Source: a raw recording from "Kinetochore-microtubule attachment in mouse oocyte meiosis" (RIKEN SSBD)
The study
The authors examine how kinetochore-microtubule attachments are regulated during meiosis I in mouse oocytes, considering Aurora B/C kinase, PP2A-B56 phosphatase and the stretching of bivalents (paired homologous chromosomes).

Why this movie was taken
It is one of a set of recordings of oocytes expressing 3mEGFP-PP2A-B56ε, with or without monastrol, a kinesin-5 inhibitor that interferes with bipolar spindle formation. The file name includes monastrol, but the set mixes conditions and this oocyte's treatment is not recorded. Left: confocal fluorescence, a maximum projection of 25 planes 1 µm apart; green is the PP2A-B56ε fusion, magenta is an unnamed marker of chromosomes or kinetochores. Right: transmitted light, middle plane. The field is 30 µm wide. There are 43 frames about 15.1 min apart, from 0 to 632.6 min; the stage at time 0 is not recorded. Seven frames are missing and black. Whole-field jumps are probably microscope re-centring. Images are smoothed, gamma 0.8, with fixed contrast per channel set for this movie alone; a weak channel can show mostly background, and bleaching is uncorrected. The projection hides depth.

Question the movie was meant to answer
Where is PP2A-B56ε relative to the magenta-marked structures over time, and does its signal there change?

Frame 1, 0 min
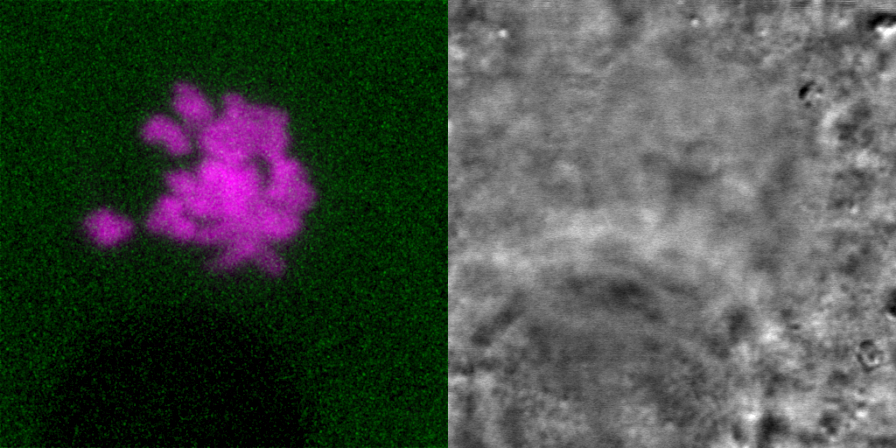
A mouse oocyte in meiosis I must separate 20 bivalents, each a pair of homologous chromosomes held together by crossovers and cohesion. Normally, a spindle assembles without centrosomes, becomes bipolar and pulls the two homologs' kinetochores toward opposite poles, stretching the bivalent. Aurora B/C kinase destabilises kinetochore-microtubule attachments by phosphorylating kinetochore proteins, and PP2A-B56 opposes it, helping attachments stabilise. The recording asks where the phosphatase sits as the chromosomes become organised. If monastrol is present, it would hinder spindle bipolarity and thus stretching, but this oocyte's treatment is unknown.

The chromosomes are already condensed, and their marker fills whole chromosome bodies, so it probably labels chromatin. Most are crowded into an irregular cluster, with a few bivalent-sized bodies at its edge and one well apart; none form a metaphase plate. With no clear nuclear boundary around them, this is probably early prometaphase I, soon after nuclear envelope breakdown, though overlap in the projection could hide some order. PP2A-B56ε shows only a faint, diffuse cytoplasmic haze, perhaps partly background, with no distinct kinetochore foci. A large round body beside the chromosomes excludes it, possibly an oil droplet left by microinjection. The spindle itself is unlabelled, so its shape must be inferred from the chromosomes.

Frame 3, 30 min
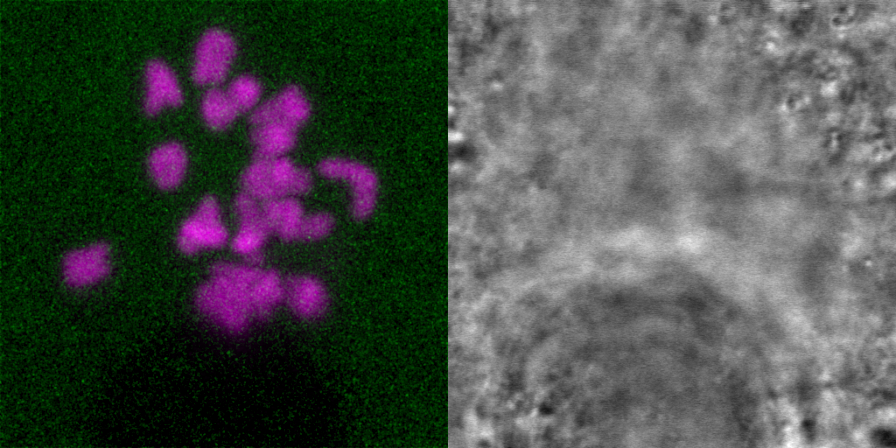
The bivalents are moving apart, turning the crowded cluster into a loose group about 20 µm long with cytoplasm between its members. Gaps already run through the cluster by 15 min and widen by 30 min, when several bivalents stand alone, one as a long curved rod at the edge. This supports early prometaphase. In other mouse oocytes, microtubules grow into a ball among the chromosomes after nuclear envelope breakdown and drive them outward onto its surface, partly by motors on the chromosome arms. That is probably happening here, although the projection flattens any shell or ring.

The bivalents share no axis and form no plate, and most remain compact, so there is no sign of consistent stretching between opposite poles. A young spindle and one blocked by monastrol could both look like this. PP2A-B56ε stays diffuse, without clear foci on the now separated chromosomes, so any kinetochore pool is too weak to detect here.

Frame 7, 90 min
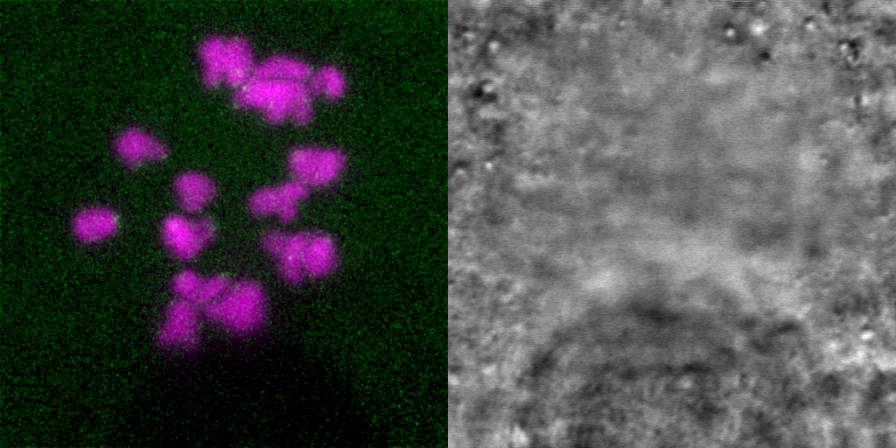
The bivalents keep moving outward, and PP2A-B56ε begins to show faint concentrations on them. By 60 to 75 min the chromosomes line an incomplete ring or shell around a largely chromosome-free centre, and at 90 min they are regrouping along it rather than forming a plate. This fits a microtubule mass growing in the middle and holding chromosomes at its surface, although the spindle remains unseen.

Weak PP2A-B56ε spots are absent at 30 min, detectable on a few bivalents at 60 min and more frequent by 75 to 90 min. Several sit at chromosome tips or edges facing the central space, and some of those tips taper inward. These are probably kinetochores or centromeres recruiting the phosphatase, with microtubules perhaps pulling on them, but no kinetochore marker confirms this and many bivalents lack a clear spot. Without a shared stretching axis, the arrangement still fits either early normal prometaphase or a monastrol-blocked spindle.

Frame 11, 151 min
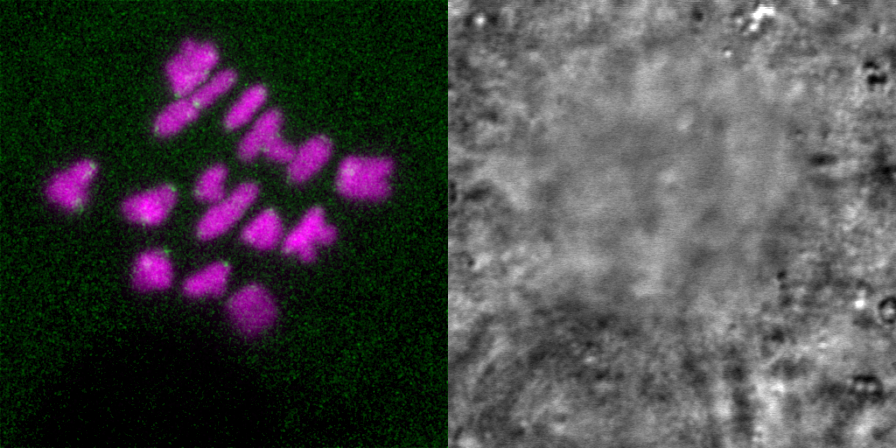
Many bivalents now align and elongate along a common axis, the first sign that the unseen spindle is pulling them from two sides. At 105 min they still formed a loose ring with mixed orientations; by 151 min several are slender, parallel rods, some nearly 5 µm long. The change falls within a gap in the recording, so its speed is unknown. Parallel rods, rather than rods radiating from one point, favour a bipolarising spindle over a fully monastrol-blocked one, though partial inhibition or release from the drug remain possible. The granule-poor cytoplasm around the bivalents, probably the microtubule-filled region, is still almost round, so the spindle has an axis but has hardly elongated.

The bivalents lie in two or three staggered rows, not a single plate. Central ones are rods while several at the edge remain compact; in other mouse oocytes bivalents in the inner equator also stretch first (PMC12457643).

PP2A-B56ε on the chromosomes has roughly doubled since 105 min but is still weak. Its foci often sit at rod ends or tapered tips, where pulled kinetochores would be expected. The outlying body is larger than most bivalents and two-lobed, so it may be two bivalents overlapping in the projection, and the attachment of either cannot be read from its foci. More phosphatase may be accumulating as tension develops, but these images cannot show which causes which.

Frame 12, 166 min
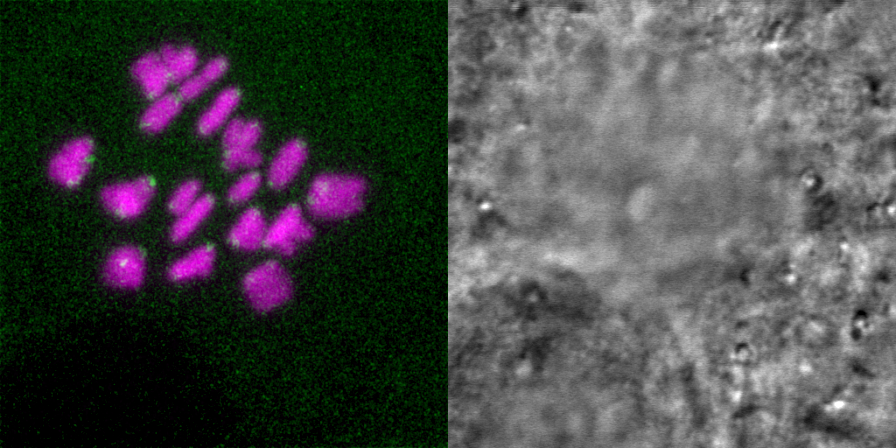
More bivalents now carry PP2A-B56ε at both ends, as expected if their two homologs' kinetochores are turning toward opposite spindle poles. Several aligned rods that had at most one clear spot at 151 min now have a weak focus at each tip, and the signal on chromosomes keeps rising overall. The two strongest foci are on edge bivalents: one caps the tapered end of the bivalent near the outlying body, with a much fainter counterpart, and the other lies over the middle of a round bivalent. Recruitment therefore looks uneven between kinetochores, though depth or orientation could contribute.

The rods keep their common axis, strengthening the case for a bipolarising spindle. They remain in staggered rows with little further lengthening, so attachments probably hold many bivalents along the axis without yet bringing them to one plate. Rounder bivalents persist at the edge; the one with a focus over its middle may be tilted in depth. The outlying body shows about four foci in two close pairs, as expected for two overlapping bivalents, so it should not be read as one unattached chromosome. More phosphatase could help stabilise attachments, but this movie shows only its location, not its activity.

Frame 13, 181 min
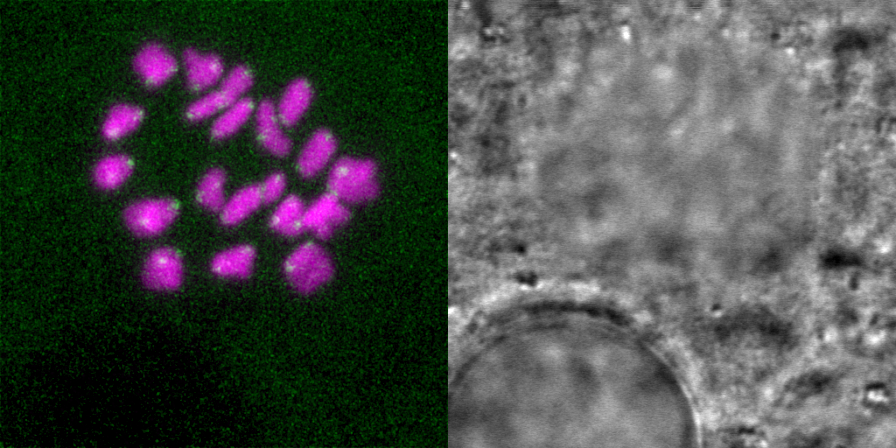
The bivalents reopen into an irregular ring or curved sheet instead of closing into a plate, so the unseen spindle is still reorganising them. The crowded upper group loosens, the outlying body resolves into two small bivalents about 3 µm long, and a chromosome-free space about 5 µm across appears in the middle. The upper and central rods keep their common axis but do not clearly lengthen. In other mouse oocytes, prometaphase bivalents form a belt around the spindle; a tilted belt could produce this view, so the earlier "staggered rows" may be partly a projection effect. Monastrol-weakened bipolarity remains possible because the edge bivalents are still compact.

PP2A-B56ε keeps accumulating: its foci brighten by about a fifth while the chromatin signal hardly changes, and the total on chromosomes is about half as much again as at 151 min. Foci persist at many rod tips, and the round bivalent at the lower edge now has clearer ones. Of the two resolved bivalents, the upper carries foci near opposite ends, roughly along the shared axis, whereas the lower has its brightest focus toward the central space. A rise without clear lengthening of the rods suggests that recruitment does not wait for stronger stretching.

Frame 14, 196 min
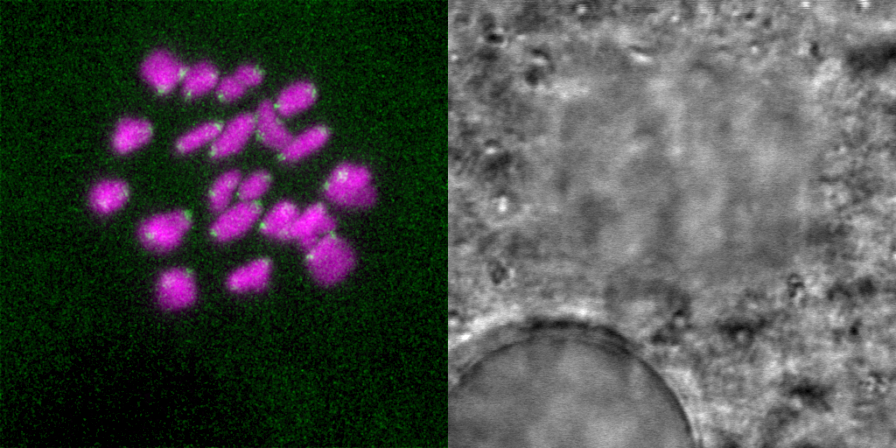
The bivalents space out further while many keep the shared axis, so the unseen spindle still orients them without yet gathering them into a plate. About 20 bodies can now be told apart, matching the full set of bivalents. The upper rods spread into two rows, but the rods do not consistently lengthen, so bipolar pull has probably not increased much.

PP2A-B56ε foci brighten again, by roughly 15%, and more aligned rods, including several upper ones and the largest central one, carry a focus at or just beyond each tip. This supports kinetochore or centromere recruitment on bivalents whose homologs face opposite ways. The larger, rounder bivalents at the upper and lower edges instead keep both visible foci on the side facing the group, as they did at 181 min. They may be held at the spindle surface by their kinetochores with their arms outside it, either before bi-orientation or while tilted in depth; the projection cannot decide. PP2A-B56ε on these compact bivalents shows that its recruitment does not require full bipolar stretching.

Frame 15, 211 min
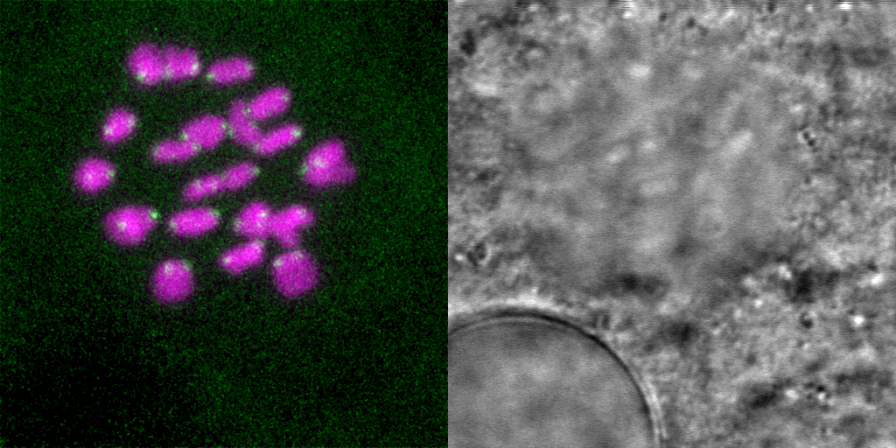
The bivalents turn together, so the unseen spindle is probably rotating and carrying their shared axis with it. Many left-hand, central and upper rods swing by roughly 15 to 30° in the same direction, while those at the upper right turn less. Two small central rods, side by side at 196 min, now lie nearly end to end. One bivalent in the upper group still lies across the axis. The rods do not lengthen or gather into a plate, so this is reorientation without clear evidence of stronger pull.

PP2A-B56ε foci turn with the rod tips, as expected for kinetochore- or centromere-bound protein. A small bivalent at the left edge and the lowest rod now show foci at both ends more clearly, suggesting better bi-orientation, although a change in tilt could also reveal them. The two large, round lower-edge bivalents still keep both foci on their group-facing side, so their orientation stays uncertain. The total signal on chromosomes rises a little more and is now about twice its 151 min level relative to chromatin, although individual foci brighten unevenly. In other mouse oocytes, PP2A-B56 is reported to accumulate at kinetochores through meiosis I independently of tension, progressively favouring stable attachment (PMC7072534); this rise on unlengthened rods fits that.

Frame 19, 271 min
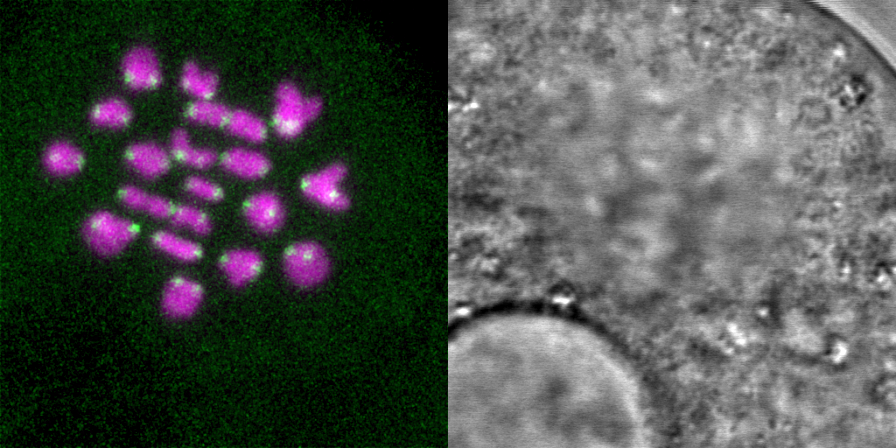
The unseen spindle probably keeps rotating with the bivalents attached: over the hour the shared axis of the rods swings fairly steadily through roughly 40°, and the rods stay nearly parallel without clearly lengthening. They still form no plate, and the granule-poor cytoplasm around them is only slightly oval, about 20 by 16 µm, so orientation is maintained without evidence of stronger pull.

The edge bivalents become easier to read. Several, including two V-shaped ones on the right, point their chromosome arms outward and their PP2A-B56ε foci inward, as if microtubules hold the kinetochores while pushing the arms away. On some upper ones the two inward foci are well separated along the shared axis, so inward-facing foci need not mean unopposed homologs. The lower-right round bivalent, with close-set foci, is a better candidate for incomplete bi-orientation.

PP2A-B56ε rises strongly on the chromosomes, by roughly 70% relative to chromatin over this hour. Foci brighten on most bivalents, and one of the brightest caps the tapered tip of the large left-hand bivalent. Recruitment therefore continues while the rods stay the same length, which argues that visible stretching does not drive it. The oocyte edge now lies about 7 µm away, but stage re-centring prevents reading this as spindle migration.

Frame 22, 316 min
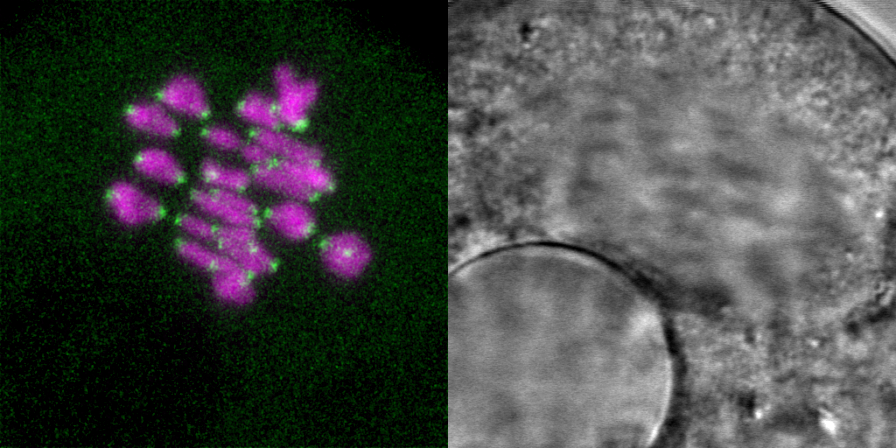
The bivalents are gathering across the spindle while more of them become bi-oriented, so congression toward a plate has probably begun. By 301 min the right-hand V-shaped bivalent has moved in among the rods, and by 316 min most bivalents form an overlapping band roughly perpendicular to their shared axis. Four lag toward one side and the round one lies alone on the other, so the plate is incomplete. In transmitted light the granule-poor region that has surrounded the bivalents for hours narrows from about 20 by 16 µm at 271 min to 22 by 14 µm, with streaks along the shared axis. It is probably the spindle region, so the spindle appears to be elongating as congression starts. This strengthens the case for bipolarity and argues against a lasting full monastrol block.

Several compact edge bivalents have turned parallel to the rods and now carry PP2A-B56ε at opposite tips, sometimes just beyond the chromatin, as expected for pulled kinetochores. The long rise in total signal now levels off: it changes by less than a tenth relative to chromatin. The bright focus on the left-hand bivalent fades toward the level of the others, while the upper V-shaped bivalent keeps a conspicuous one, so kinetochores still differ. The isolated bivalent's foci, one facing the group and one over its middle, still suggest incomplete bi-orientation or tilt.

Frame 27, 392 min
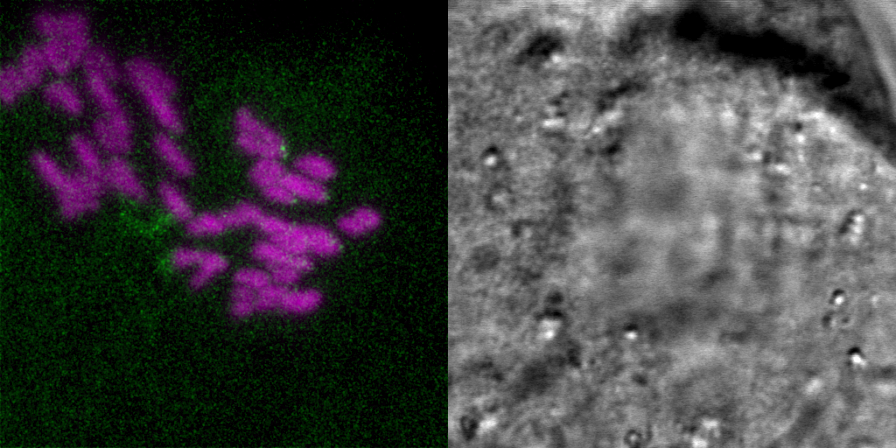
The homologs have probably separated: the bivalents finished gathering, and the oocyte entered anaphase I between 377 and 392 min. By 346 min most of the lagging bivalents had joined the rods, by 361 min the round isolated one had reached them, and by 377 min all formed a compact but still staggered array about 14 µm across, with PP2A-B56ε at many rod tips. At 392 min the chromatin lies in two main groups roughly 14 µm apart, with thinner, V-shaped bodies that resemble dyads. A chain of chromatin still spans the gap, so separation is incomplete or some chromosomes lag. This shows a working, if loosely organised, bipolar spindle.

Most PP2A-B56ε foci vanish in the same interval, too fast for bleaching alone. In other cells BubR1, which recruits B56, leaves kinetochores at anaphase as Cdk1 activity falls; that is likely here. A diffuse patch between the groups may be central spindle. The droplet's absence means the focus or view shifted, so cortical distances cannot be compared.

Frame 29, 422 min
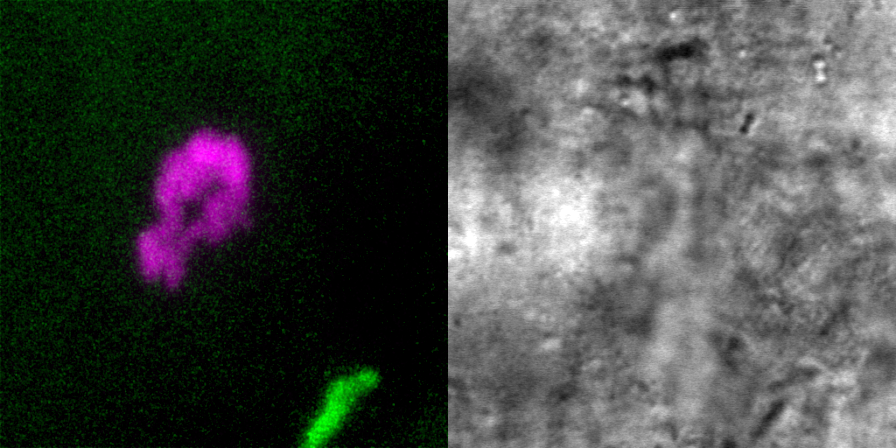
The oocyte has probably completed the physical separation of homologs and is now in late anaphase or telophase I, with PP2A-B56ε moved to the spindle midzone. Individual dyads can no longer be told apart. They have packed into one bright, ring-like mass about 8 by 11 µm, with two blunt projections that may be late-arriving chromosomes. The other set is presumably outside the field, so equal segregation cannot be checked.

About 17 µm away, PP2A-B56ε fills an intense bar at least 6 µm long, cut off by the field edge and lying roughly across the line to the chromatin. This supports central spindle as the identity of the weak patch at 392 min. It is now probably compacting into a midbody as the furrow closes, although no furrow is clear. In other dividing cells, KIF4A recruits PP2A-B56 there, where it opposes Aurora B. The chromatin has no distinct foci, so the phosphatase has probably redistributed rather than simply disappeared.

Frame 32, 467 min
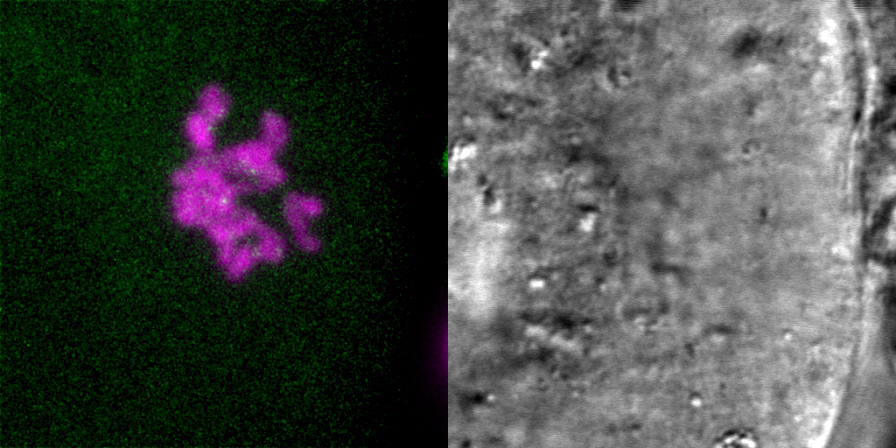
The oocyte has probably completed polar body extrusion and entered prometaphase of meiosis II without forming a visible interphase nucleus. The dyads stay packed through 437 and 452 min, when their mass is only about 5 by 10 µm, perhaps partly because it is seen edge-on. By 467 min they have opened into a loose cluster about 10 by 13 µm, with one dyad-sized body standing apart. In other mouse oocytes, Cdk1 activity recovers and a new spindle forms around still-condensed chromosomes; that is likely here, though the spindle is unseen.

Weak PP2A-B56ε foci reappear on several chromosomes at 467 min, suggesting centromeres or kinetochores recruit it again. In other oocytes, PP2A-B56 there also protects the cohesion holding sister chromatids together.

A smooth oocyte boundary now lies between this set and the midzone signal, supporting a midbody; little of that signal remains in the field, so its disassembly cannot be judged. Dim chromatin beyond the boundary is probably the polar body set.

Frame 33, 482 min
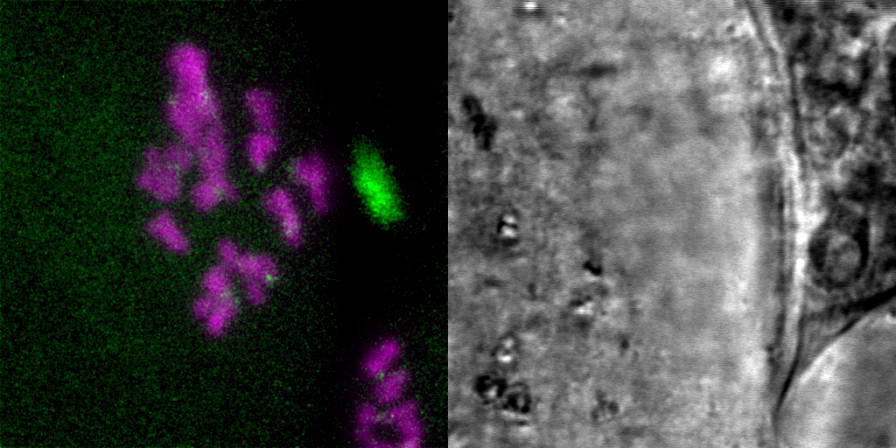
The dyads in the oocyte are spreading apart again, as expected in prometaphase II while a new, unseen spindle grows among them. The loose cluster of 467 min now extends over about 20 µm; several dyads stand alone or in pairs, some only a few micrometres from the oocyte edge, and no plate has formed. PP2A-B56ε makes weak foci on some of them, so centromeric or kinetochore recruitment persists, but without an obvious rise.

The second chromosome set is now clearly visible beyond the boundary as separate, still condensed dyads, overlapping a smooth, rounded profile that is probably the polar body. This strengthens the case for completed homolog segregation, although the set is cut off and cannot be counted. It carries faint foci too.

The intense PP2A-B56ε bar, back in view, lies just outside the oocyte edge, about 5.5 by 2.5 µm. It is probably the midbody, so this pool survives an hour after 422 min while chromosomes have already re-entered meiosis II. Its offset from the polar body chromosomes leaves their exact connection unclear in projection.

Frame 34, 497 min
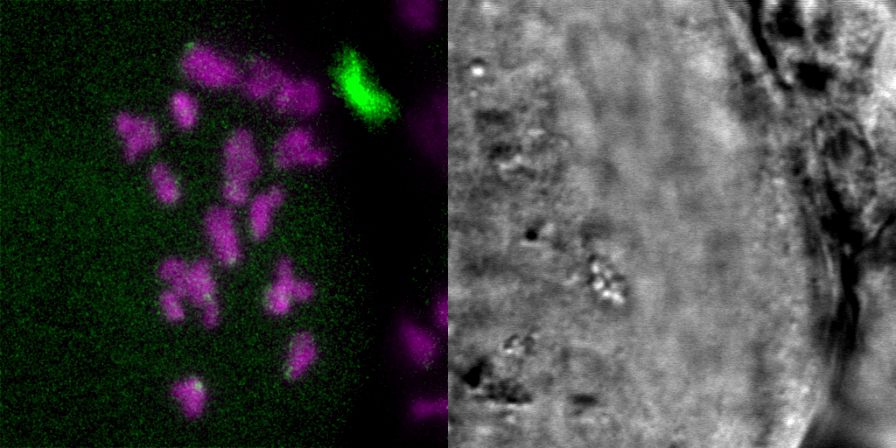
The dyads scatter further, so the oocyte is still in prometaphase II, with forces pushing its chromosomes apart rather than gathering them. The long, packed column of 482 min has broken up into single dyads and small groups, and the set now spans roughly 25 µm. In other mouse oocytes, a microtubule mass growing among the chromosomes can drive this dispersal; that is probable here, though the spindle is unseen. A few central dyads lie roughly parallel, but the others point in various directions and no plate has formed, so bi-orientation cannot be claimed.

PP2A-B56ε keeps weak foci on some dyads. On the two outlying lower ones they sit at an edge, as centromeric protein would, but many dyads have none and there is no general rise. By contrast, the probable midbody pool persists at about 5.5 µm long, now bent with a brighter core, perhaps through compaction or a changed view of it. The dimmer chromatin outside the oocyte is probably the polar body set, now partly out of focus or range, so its apparent scatter is hard to interpret.

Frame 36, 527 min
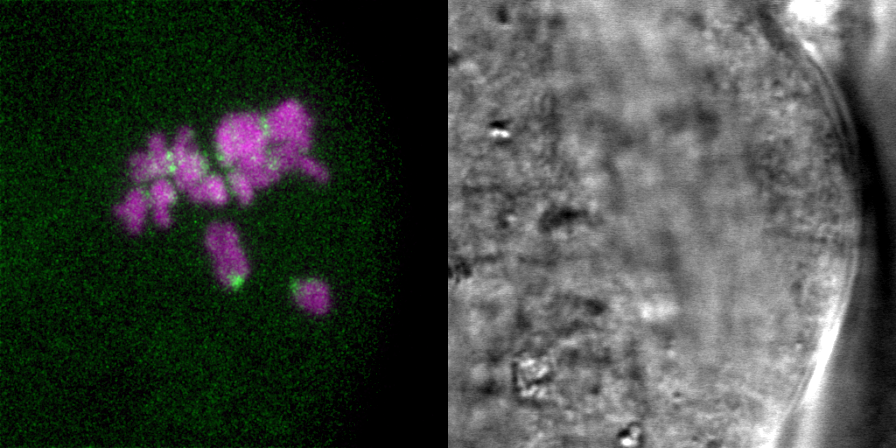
The dyads are being gathered instead of scattered, so the unseen meiosis II spindle has probably begun congressing them, and PP2A-B56ε is loading onto them quickly. The set that spanned about 25 µm at 497 min now forms an irregular band about 15 µm long, with two dyads left outside. Arms project from both sides of the band, as expected around a forming plate, but crowding hides individual orientations. The band runs toward the nearby oocyte edge, so if it is a plate, the spindle probably lies roughly parallel to the cortex, as is common in other mouse oocytes.

PP2A-B56ε per unit of chromatin roughly triples within these 30 minutes, while the total chromatin signal changes by less than a tenth, so recruitment is the best explanation; better focus or overlap alone would raise both. This one interval raises it above the level reached during hours of meiosis I prometaphase. Foci are crisper and cluster within the band, some as close pairs that could be sister centromeres or kinetochores. One of the brightest caps the outlying rod at the end facing away from the band, suggesting it is not yet bi-oriented, though tilt could contribute. The midbody and polar body are out of view, so their fate is unknown.

